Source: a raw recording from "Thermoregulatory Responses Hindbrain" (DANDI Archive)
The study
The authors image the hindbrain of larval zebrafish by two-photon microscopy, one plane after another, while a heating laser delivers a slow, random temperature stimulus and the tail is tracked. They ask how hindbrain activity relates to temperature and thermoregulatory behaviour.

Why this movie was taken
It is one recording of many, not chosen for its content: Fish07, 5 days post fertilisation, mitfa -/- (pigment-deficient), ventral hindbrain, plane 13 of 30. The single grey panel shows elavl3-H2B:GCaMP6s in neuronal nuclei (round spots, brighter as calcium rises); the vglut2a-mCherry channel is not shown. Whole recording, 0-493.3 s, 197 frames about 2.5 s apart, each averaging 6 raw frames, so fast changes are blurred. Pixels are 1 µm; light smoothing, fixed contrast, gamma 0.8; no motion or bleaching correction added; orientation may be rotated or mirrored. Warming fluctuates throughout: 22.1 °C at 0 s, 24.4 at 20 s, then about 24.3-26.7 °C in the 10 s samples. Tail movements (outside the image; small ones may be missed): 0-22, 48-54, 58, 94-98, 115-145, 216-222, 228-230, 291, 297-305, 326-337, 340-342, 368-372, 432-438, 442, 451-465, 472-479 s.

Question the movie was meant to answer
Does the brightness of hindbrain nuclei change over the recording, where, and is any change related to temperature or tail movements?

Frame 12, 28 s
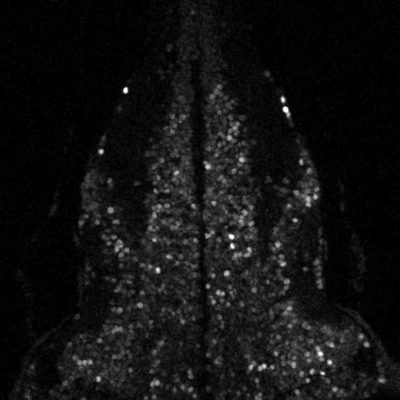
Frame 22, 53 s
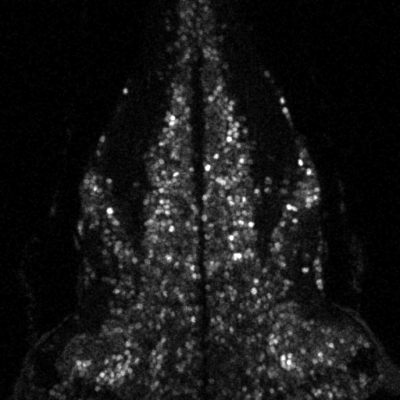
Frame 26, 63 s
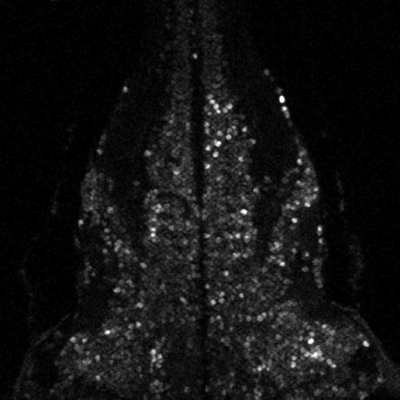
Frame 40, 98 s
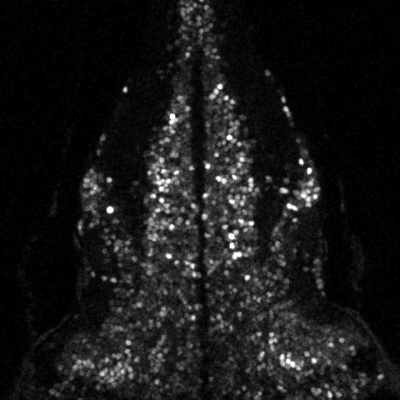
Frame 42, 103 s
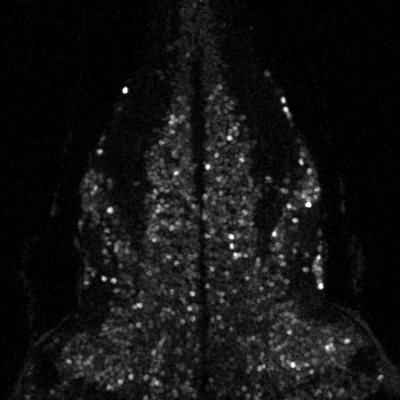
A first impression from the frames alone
A midline-adjacent group recurs in quiet periods across the whole recording. A few neurons in about the same place stand out at 28, 63-70, 151-169, 196, 237-252, 294, 322, 352-365, 408, 451 and 493 s, nearly all while the columns are low. They are faint or reduced to one cell at 83 and 267 s, so they are not simply nuclei rich in indicator. Earlier notes mention only one or two of these episodes, as intermittent firing. Inference: a quiet-state population that gains activity as swimming ends. A raphe or other neuromodulatory identity is possible from its place near the midline but is not shown. During bouts nearby nuclei are also bright, so lower contrast or a shift in depth could hide the group then.

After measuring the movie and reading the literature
Midline "quiet" cells are not one group
Cells beside the midline of the front hindbrain do stand out between swims, but only one of the five checked dimmed at all ten swim episodes tested, possibly helped by tissue movement, while the others flickered regardless of swimming or rose with it, and two of them were active when a cell across the midline was not.

The first reader proposed that a handful of cells beside the rostral midline form one population released when swimming stops. First, what could not be tested: eye position, turn direction, cell type, atlas position and true depth are all missing, so circuit identity is inference, and a focus change during swimming cannot be fully excluded.

The cells are real nuclei at fixed places, 10-40 µm right of the midline, and they are often conspicuous at the listed times. But different subsets are bright each time. Of five followed, C rises in nine of ten tested bout clusters; A, D and E fall in four, six and six, with no significant relation to movement; only B falls in all ten. A is bright about equally often in quiet and in bouts (33% and 29% of frames), yet ranks among the three brightest local nuclei in 46% and 14%. For these three cells, the quiet-state appearance is largely contrast: swimming brightens the neighbours. Display scaling is fixed, and six-frame averaging blurs timing but would not create this.

B drops to a mean 0.62 of its earlier level, reaching its minimum about 5 s after onset, then overshoots slightly. This could be a swim-suppressed neuron. Several measurements speak against certainty. The dip size follows that of an edge nucleus across bouts (r 0.81). Removing that nucleus and image shift leaves a weak relation to movement (-0.29, p 0.037); removing template correlation too leaves none (-0.04), although that control is itself changed by real activity. B also did not fall at the brief events at 58, 228 and 442 s. In its favour, immediate neighbours C and G brighten. I put a neural origin at about 55%.

A and E rise together in quiet (r 0.52) and both oppose H across the midline (-0.44, -0.52), with the same signs in both halves; D does not do so significantly. Seed maps divide the rostral hindbrain into paramedian stripes of opposite sign. Same-side correlation exceeds cross-side correlation among 54 nuclei, is largest near the true midline, and repeats in two of three other fish, clearly in one. This resembles the left-right oscillator of rhombomeres 2-3, the nearest known result. A clear 20 s rhythm was absent, and no cell tracked temperature.

Plane-wide, seven of 603 nuclei fall in all ten clusters, more than chance, but the looser correlation count is not above chance. No source paper was found (a check is the record only). The best reading is a known kind of left-right activity in two cells, contrast for three, and one possible, unproven swim-suppressed cell.

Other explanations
1) One quiet-state population released as swimming ends: against, C rises in 9 of 10 bouts, A/D/E fall in 4, 6 and 6 of 10, and they fire at different times; about 5%. 2) Focus/tissue movement produces B's dip: for, the dip follows an edge nucleus (r 0.81), disappears with the template control, B tracks template correlation even in quiet (0.34) and row shift (-0.40); against, neighbours C (7-8 µm) and G brighten, 12 of 17 edge nuclei rise on average or more, 17 of 18 low-variance neighbours are at >=0.97 of their quiet level (brightening neighbours may lift these), and B declines over about 5 s; about 40%. For A/E, movement cannot give opposite signs on the two sides readily; <10%. 3) Indicator-rich static nuclei: rejected, A varies about 17-176. 4) Temperature: no support; about 5%. 5) Raphe/serotonergic identity of B: untested, about 10%. 6) Saccade or fixation cells: untested, about 20%.

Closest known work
Nearest: PMC5608914 (Wolf 2017, passages opened): four stripes in rhombomeres 2-3 whose sides are active in alternation, period about 20 s even with eyes fixed; same paramedian opposition, but our rhythm is not clear and no gaze is recorded. PMC4841782 (Dunn 2016, passages opened): the turning region in rhombomeres 2-3, active on the side of the turn; same apparent region, no turn direction here. PMC10171858 (passages opened): slow alternation of the turning region, switching faster in warmer water; no temperature relation was detected here. PMC8260785 (passages opened): tonic and pre-saccadic hindbrain cells; cannot be tested here. PMC13384494 (passages opened): dorsal raphe activity elevated in quiescence; same sign as B, identity unknown. PMC10166860 (passages opened): rhombomere 1 heading cells and rhombomere 2-3 left/right swim-correlated clusters. PMC6134141 (passages opened): stimulus-suppressed pixels, mostly cerebellar. Left as new: at most one swim-suppressed nucleus near the oscillator, unproven.

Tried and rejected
A check: registration failed on a keyword. A single group trace was rejected because it mixes opposite cells. A check: nucleus list and traces were in different order, so all its results except B's trace are discarded; repeated correctly in a check. A check: 31-33 nuclei with r<-.3 do not exceed the circular-shift 95% level (38), and the rostral-midline box gives 3 of 39 against a null 95% of 4; the stricter 10-of-10 count does exceed chance (7 of 603), so the plane-wide evidence is mixed. Mirror-pair idea for bout-suppressed nuclei: not supported, one position turned out to hold a swim-active nucleus and others are inconsistent. A clean 20 s oscillation was not found.

